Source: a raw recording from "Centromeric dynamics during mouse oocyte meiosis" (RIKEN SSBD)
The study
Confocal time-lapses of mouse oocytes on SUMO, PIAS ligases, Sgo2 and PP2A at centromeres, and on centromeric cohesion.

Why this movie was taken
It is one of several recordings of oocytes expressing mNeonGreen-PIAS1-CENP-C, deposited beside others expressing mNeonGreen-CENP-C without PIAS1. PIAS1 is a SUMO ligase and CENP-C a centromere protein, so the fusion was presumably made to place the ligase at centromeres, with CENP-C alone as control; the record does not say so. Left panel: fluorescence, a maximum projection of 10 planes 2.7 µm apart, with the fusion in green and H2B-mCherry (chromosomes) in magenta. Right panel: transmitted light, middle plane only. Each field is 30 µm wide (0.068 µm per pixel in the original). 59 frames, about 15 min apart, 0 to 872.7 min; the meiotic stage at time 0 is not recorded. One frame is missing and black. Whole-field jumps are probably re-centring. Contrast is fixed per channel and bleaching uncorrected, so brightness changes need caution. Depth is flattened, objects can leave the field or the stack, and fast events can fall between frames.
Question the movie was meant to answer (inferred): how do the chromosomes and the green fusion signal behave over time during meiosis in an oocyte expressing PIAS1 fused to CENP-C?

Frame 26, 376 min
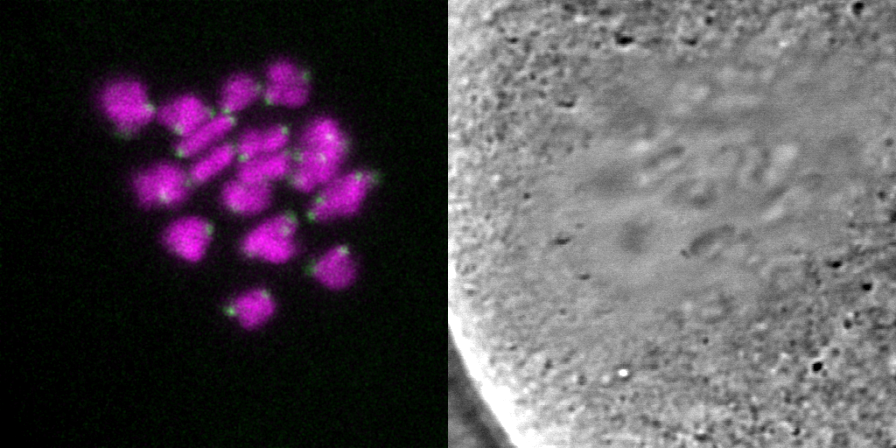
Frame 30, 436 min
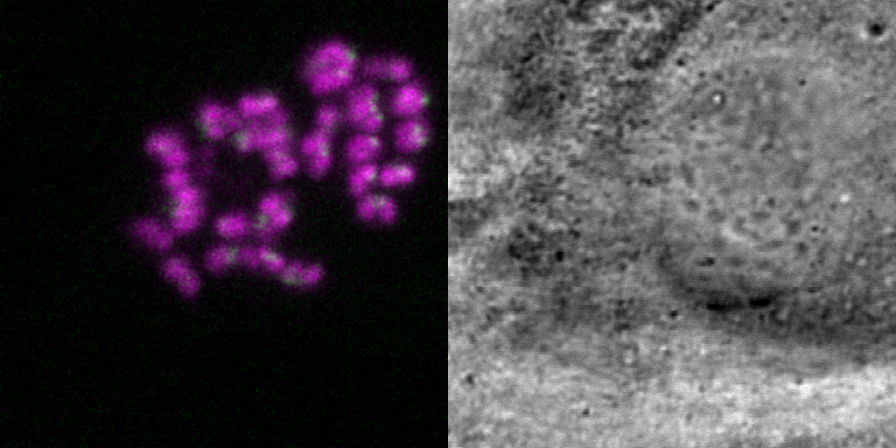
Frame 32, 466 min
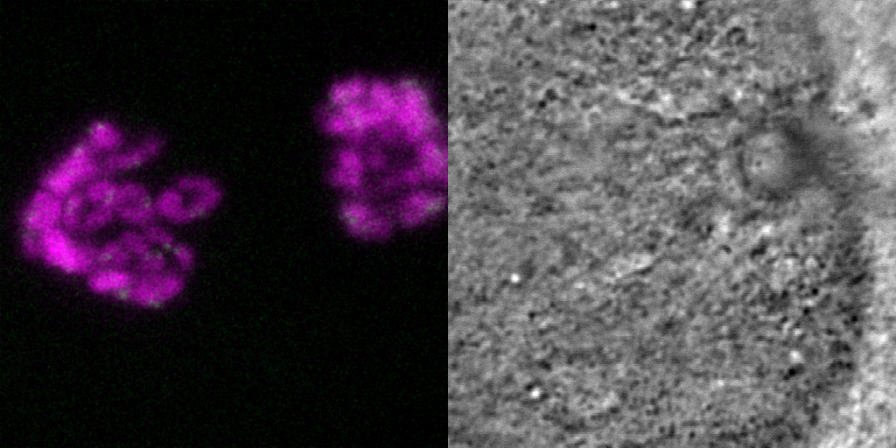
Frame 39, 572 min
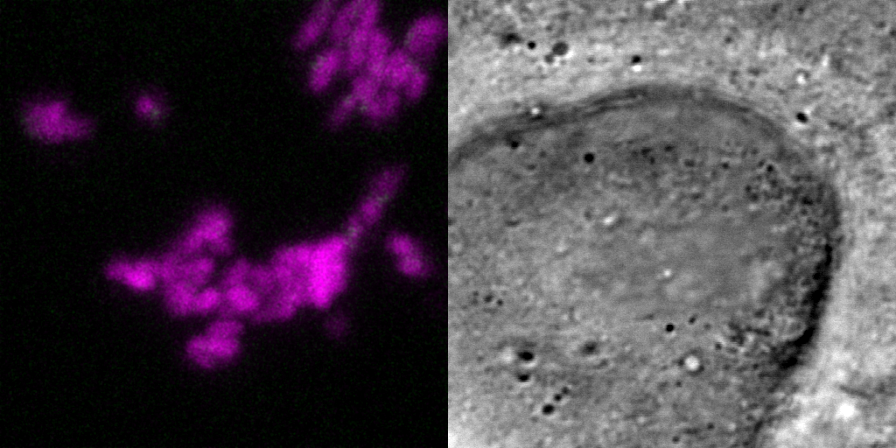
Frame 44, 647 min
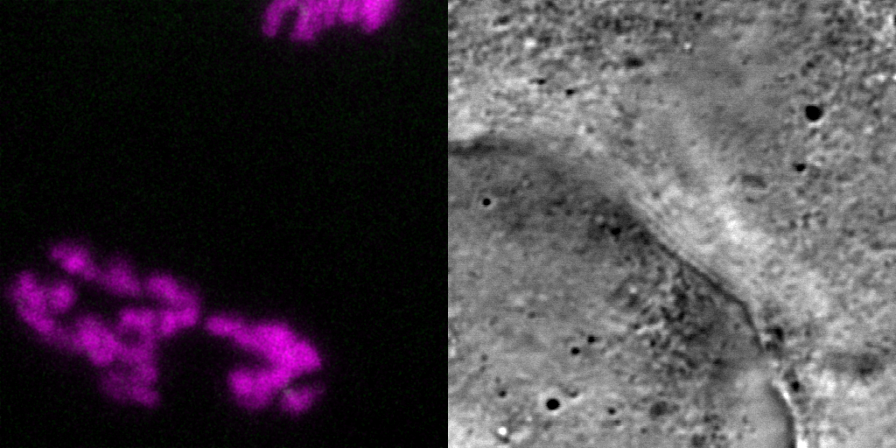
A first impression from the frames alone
The oocyte's chromosomes scatter widely about 1.5-2 h after anaphase I, then regroup. Seen: the set is compact at 482-497 min, loosens at 512 min, and at 542 min about ten separate bodies lie across the field. By 572 min many are again a parallel bundle, with several strays. Known: oocytes pass to meiosis II without rebuilding a nucleus and normally keep their chromosomes grouped. Centromeric cohesin must survive this interval to hold sisters together, and centromeric SUMO has been implicated in that maintenance. Inference: the meiosis I spindle may be lost before a new one captures the chromosomes, or loss of centromeric cohesion may release single chromatids in this window. Earlier notes report scattering in both sibling PIAS1 oocytes but a compact array in the one CENP-C-only oocyte seen after division.

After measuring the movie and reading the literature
Egg chromosomes spread between divisions, probably normally
After the first division, the chromosomes kept by the egg spread apart and regroup in 4 of 4 mouse eggs carrying the fusion protein; the timing matches published eggs without it, so this is probably normal, although no dividing control egg from this dataset could be measured.

The decisive control is missing. Neither CENP-C-only oocyte I could open leaves metaphase I, and a third could not be opened. Nothing here can show that PIAS1-CENP-C causes, or does not cause, what follows.

A mouse oocyte goes from meiosis I straight into meiosis II, and its chromosomes must be captured by a new spindle. The first reader saw them scatter after anaphase I and suspected loss of the spindle or of cohesion.

The scatter is seen. The set outside the polar-body outline, with brighter green than the polar-body clump on 11 of 11 bodies at frame 37, goes from one mass at frame 34 (mean radius 3.6 µm) to at least 11 bodies at frame 37 (8.9 µm), then regroups. It occurs in 4 of 4 PIAS1-CENP-C oocytes, starting about 75-106 min after the first anaphase frame, with 15-20 min uncertainty. Projection and field clipping affect the numbers but would not create separation and regrouping at the same stage in four oocytes.

The best explanation is already in print. In six mouse oocytes with CENP-C-EGFP and no added PIAS1, chromosomes stayed compact until about 80 min after anaphase I, then individualised and congressed over 70±20 min; most moved 6-7 µm from the centre and a few up to 15 µm (PMC6680117). That this movie shows prometaphase II is inferred from timing and form; no spindle was labelled.

Several measurements go against a plain match. Mean spread is above the published typical distance in 2 of 4 oocytes (main 8.9 µm, L6 8.0-9.1 µm) and below it in 2 of 4 (L1 5.3-5.4, L28 4.9). The farthest body is 19 µm out in the main movie and about 16 in L6; a doubtful edge body gives 19 in L1. Strays last to the end in the main movie and L6. Clipping makes comparison with 3D tracking loose.

Cohesion loss as the cause is not supported, though not excluded for single bodies. Most isolated bodies carry signal expected of sister pairs, but the smallest in the main movie is near one chromatid, about 40% of the signal is missing at frame 37, and centromeres could not be counted. A short interval before spindle capture fits normal prometaphase II, hence 'partly supported'.

What is left as possibly new is the wide spread and lasting strays in 2 of 4 fusion oocytes. Dividing CENP-C-only oocytes imaged in the same way would test it. The likely source paper (Ding et al. 2018, cited) was not available to read.

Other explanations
1. Normal prometaphase II made wider by the fusion, for example by weak attachment. For: wide spread in 2 of 4 (main, L6) and lasting strays in the same 2; L6 and L28 also enter anaphase I with poorly aligned chromosomes. Against: 2 of 4 (L1, L28) are within the published range on mean spread. No dividing control. About 0.17.

2. Loss of centromeric cohesion frees chromatids and causes the scatter. For: SUMO/PIAS is cited as needed for cohesin maintenance after anaphase I; a few bodies in main, L6 and L28 have low signal (228 in main; 145-182 in L6, though some of those are polar-body pieces; 206 in L28). Against: most bodies have dyad-like signal, many are two-armed, and L6 later forms an array of elongated bodies. As main cause about 0.05; a few freed chromatids cannot be excluded.

3. Meiosis I spindle lost and chromosomes drifting before capture. Not tested directly. Against: a clear spindle-like area is visible in L6 around the scatter, and a parallel bundle forms within 30-45 min in the main movie. A brief gap in capture is compatible with normal prometaphase II. As a distinct cause about 0.03.

4. Artefact: end-on spindle view, polar-body pieces, or stage jumps. Against: green foci, position outside the polar-body outline, distances beyond plate size, 4 of 4 oocytes. Below 0.02.

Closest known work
Nearest: PMC6680117 (opened). Same: live mouse oocytes with H2B-mCherry and a CENP-C fusion; compact interkinesis, individualisation about 80 min after anaphase I, outward movement up to 15 µm, congression in about 70 min. Differs: no PIAS1, 5-min 3D tracking, and no lasting strays in the passages read. Left as possibly new: only the wider spread and lasting strays in 2 of 4 fusion oocytes, untested against a control.

PMC12436617 (opened): cites Ding 2018 for SUMO/PIAS in cohesin maintenance after anaphase I; no scattering in the passages read.

PMC8629431 (opened): REC8 and sister kinetochores after meiosis I; no scattering in the passages read.

PMC9858517 (search abstract only): splitting and scattering of sister chromatids in eggs with reduced cohesion; single chromatids in eggs, not dyads after anaphase I.

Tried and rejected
Control comparison: failed, L14 and L17 stay in metaphase I through frame 59. CENP-C L7 could not be opened, so the first reader's compact post-division CENP-C oocyte is unchecked. Green-focus counting gave 2-9 peaks per body in the main movie, mostly noise. My first L6 measurement included small polar-body pieces; leaving them out changed its mean from 8.8 to 8.0 µm and its farthest body from 16.1 to 15.8 µm at the same threshold. Body counts vary with threshold and are limited by the field edge.

Projection and excerpting: flattening 10 planes can merge bodies and shorten distances, and clipping at the field edge removes bodies and shifts the centroid. Clumps hide signal in a maximum projection, which biases the pair-versus-chromatid comparison. None of these would turn a compact set into separate bodies and back at the same stage in 4 oocytes.

